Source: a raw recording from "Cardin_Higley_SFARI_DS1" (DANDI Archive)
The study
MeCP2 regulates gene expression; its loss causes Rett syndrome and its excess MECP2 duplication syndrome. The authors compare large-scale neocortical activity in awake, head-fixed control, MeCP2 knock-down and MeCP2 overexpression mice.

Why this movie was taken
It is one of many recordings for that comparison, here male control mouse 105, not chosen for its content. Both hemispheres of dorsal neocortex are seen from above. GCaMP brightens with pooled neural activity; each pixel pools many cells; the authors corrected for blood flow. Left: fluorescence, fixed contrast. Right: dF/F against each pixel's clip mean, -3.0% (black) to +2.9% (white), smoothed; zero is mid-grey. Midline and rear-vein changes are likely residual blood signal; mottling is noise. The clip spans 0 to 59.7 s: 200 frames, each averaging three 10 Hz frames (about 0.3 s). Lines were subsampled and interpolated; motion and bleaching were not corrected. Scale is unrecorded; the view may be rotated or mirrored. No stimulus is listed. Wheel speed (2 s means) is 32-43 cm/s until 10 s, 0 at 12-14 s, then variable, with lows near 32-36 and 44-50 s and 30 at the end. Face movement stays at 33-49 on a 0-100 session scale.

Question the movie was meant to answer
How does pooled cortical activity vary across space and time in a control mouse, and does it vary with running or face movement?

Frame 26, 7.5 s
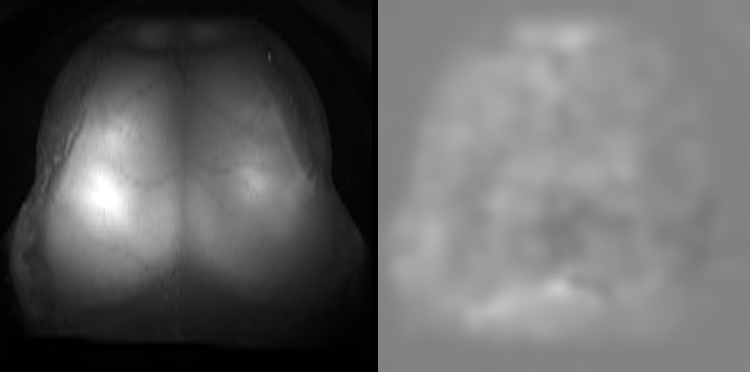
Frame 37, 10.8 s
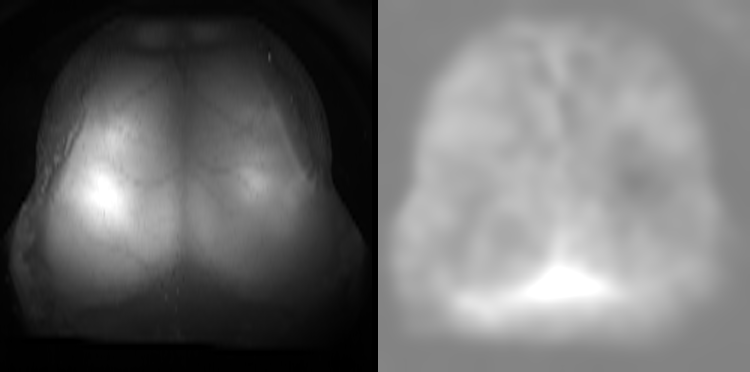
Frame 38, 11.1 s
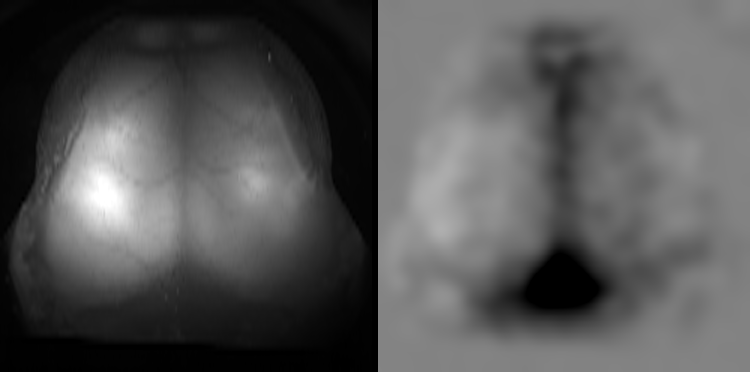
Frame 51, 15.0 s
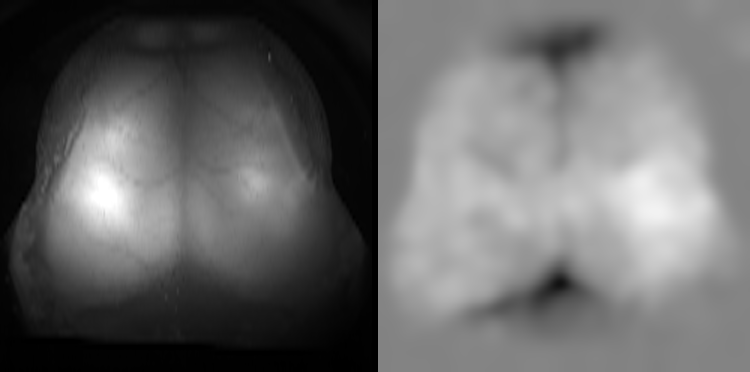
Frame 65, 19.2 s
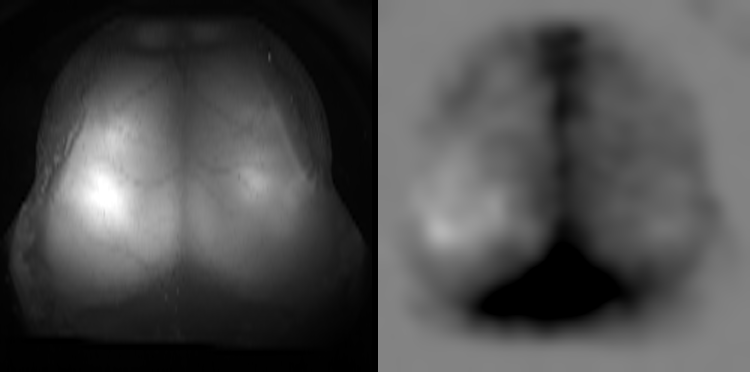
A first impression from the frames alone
Large veins flip from bright to beyond -3% within one 0.3 s frame as running ends, and stay dark for seconds. Seen: the rear confluence is strongly bright at 10.8 s, beyond the dark limit at 11.1 s and still dark at 13.5 s; a similar drop comes at 45.0 s in the later low-speed period. Reported in the summary: sinus brightness follows wheel speed (r = 0.79). Inference: locomotion squeezes the thin-walled sinuses through raised intracranial pressure, and they refill when the effort stops; overcorrection for blood could instead set the sign. The speed is more like a pressure step than vessel dilation. The sinus could act as an unplanned readout of intracranial or venous pressure.

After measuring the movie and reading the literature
Rear brain sinus dims when this mouse slows
In one mouse the large vein junction at the back of the brain dimmed at 4 of 5 slowdowns from running, once by 12.6 percentage points within about a third of a second; it probably refilled with light-absorbing blood, but the cause was not tested.

The cause cannot be tested here: there is no pressure, muscle, vessel-diameter or second-wavelength record, and wheel speed is given only in 2 s means.

What is seen is narrower than the first reader's title. The dural sinuses drain the brain and darken a fluorescence image when they fill. In mouse 105 the rear confluence falls from +4.6% to -7.9% of its clip mean between frames 37 and 38 and stays near -11% for about 3.6 s, in the unclipped panel. Flanking tissue falls by 2.6 points, and 11.5 points remain after background subtraction. Only the confluence passes -3%; the sagittal sinus dims to -1.9%.

The sinus dims at 4 of 5 slowdowns in this clip and 12 of 14 over all movies with slowdowns; one here shows nothing and one elsewhere brightens. A one-frame fall accompanies only 2 of 14, both in mouse 105, and four equally large falls occur outside slowdowns to rest. The abrupt step is thus the exception; the other two long dimmings take 1.2 and 2 s.

Three dimming events share one map (97-98% of variance), and none shows in-plane movement or a sharpness change above 1.1%. Against this, registration is less sensitive at the rear, a tiny fitted x shift correlates with the sinus, and depth movement remains possible.

Sinus brightness follows speed in 4 of 5 other movies, but after removing the cortical signal only mouse 105's two sessions beat chance. Background and flanks follow speed too, and in rec_16170822 the background does so better than the sinus. A sinus-specific effect is therefore shown for one mouse only.

The raw data were averaged over three 10 Hz frames, every fourth line was used, and zero is the clip mean. These could blur the step, and they set its apparent zero and hide its true speed, but they do not create a local 12-point fall lasting seconds. Whether frames are raw or blood-corrected is unclear; overcorrection could set the sign.

The best explanation is that sinuses hold less blood during running and refill as it slows. Squeezing by intracranial pressure is plausible but untested, and active constriction would look the same.

Most of this is known. The nearest paper opened, PMC11931294, reports a fast haemoglobin fall in draining and meningeal veins at running onset in 40 mice and suggests pressure compression. Dural constriction and vessel occlusion artefacts during running are also in print. No source paper was found. What remains new is the confluence at running offset, sometimes sub-second, in one animal. The practical message is to mask the sinuses in running-related widefield analysis.

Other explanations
Overcorrection of haemodynamics setting the sign: about 10%. The background says corrected; raw-like units and a camera offset suggest raw 470 nm counts (inference). No violet channel is available.
Brain or head movement: about 5%. For: fitted x shift correlates 0.60 with the sinus, and in linear units a 1 px shift explains 58% of the box because any darkening of a falling profile does so. Against: registration, log-gradient test and unchanged sharpness in three events. Pure depth movement that keeps cortical sharpness is not excluded.
Global light or scatter change: about 5% here, more elsewhere. Background falls 1.5 points at the step but the sinus still falls 11.5 after subtraction; in rec_16170822 the background follows speed better than the sinus.
Neural GCaMP or shared cortical signal: under 5% in mouse 105; not excluded in rec_16170822, 889 and 823, where the sinus residual after cortex does not exceed the null.
Within the vascular explanation, active constriction or arousal: 40-50%. Face movement contributes (beta 0.40 against 0.59 for speed).

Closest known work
PMC11931294 (opened), the nearest: in 40 mice, locomotion onset quickly lowers total haemoglobin in sagittal-sinus draining veins and more so in the meningeal vein, which does not go above baseline afterwards; size is independent of locomotion amount. Captions suggest Figs 1, 2 and 4 plot this. It suggests pressure compressing the veins. Same: sign, vessel class, speed, weak dependence on effort. Differs: onset-aligned spectroscopy, not the rear confluence at running offset. 
PMC4181491 (opened): most dural vessels constrict during running (-11.2%); two-photon, not sinuses. 
PMC12119086 (opened): GFP brightens at running onset through haemodynamic occlusion and a sagittal-sinus contribution is suspected; not the confluence or offset. 
PMC10942541 (opened): locomotion deforms meninges and it cites a minor pressure increase. 
PMC4764666, Gao and Drew 2016: could not be opened; known here only through PMC11931294. 
Left as new: dimming of the rear confluence at running offset, sometimes sub-second, in one mouse.

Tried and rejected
In-plane movement and defocus (not supported in three events). Duplicated frames (none). Display clipping as the source (step present in the unclipped panel). Global light change as the whole step (11.5 points remain after background subtraction). A one-frame step at every stop (rejected: 2 of 14 slowdowns). Proportionality to speed (rejected). A sinus-specific effect in all animals (not supported: residual after cortex beats the null only in mouse 105). Opening Gao and Drew 2016 failed.

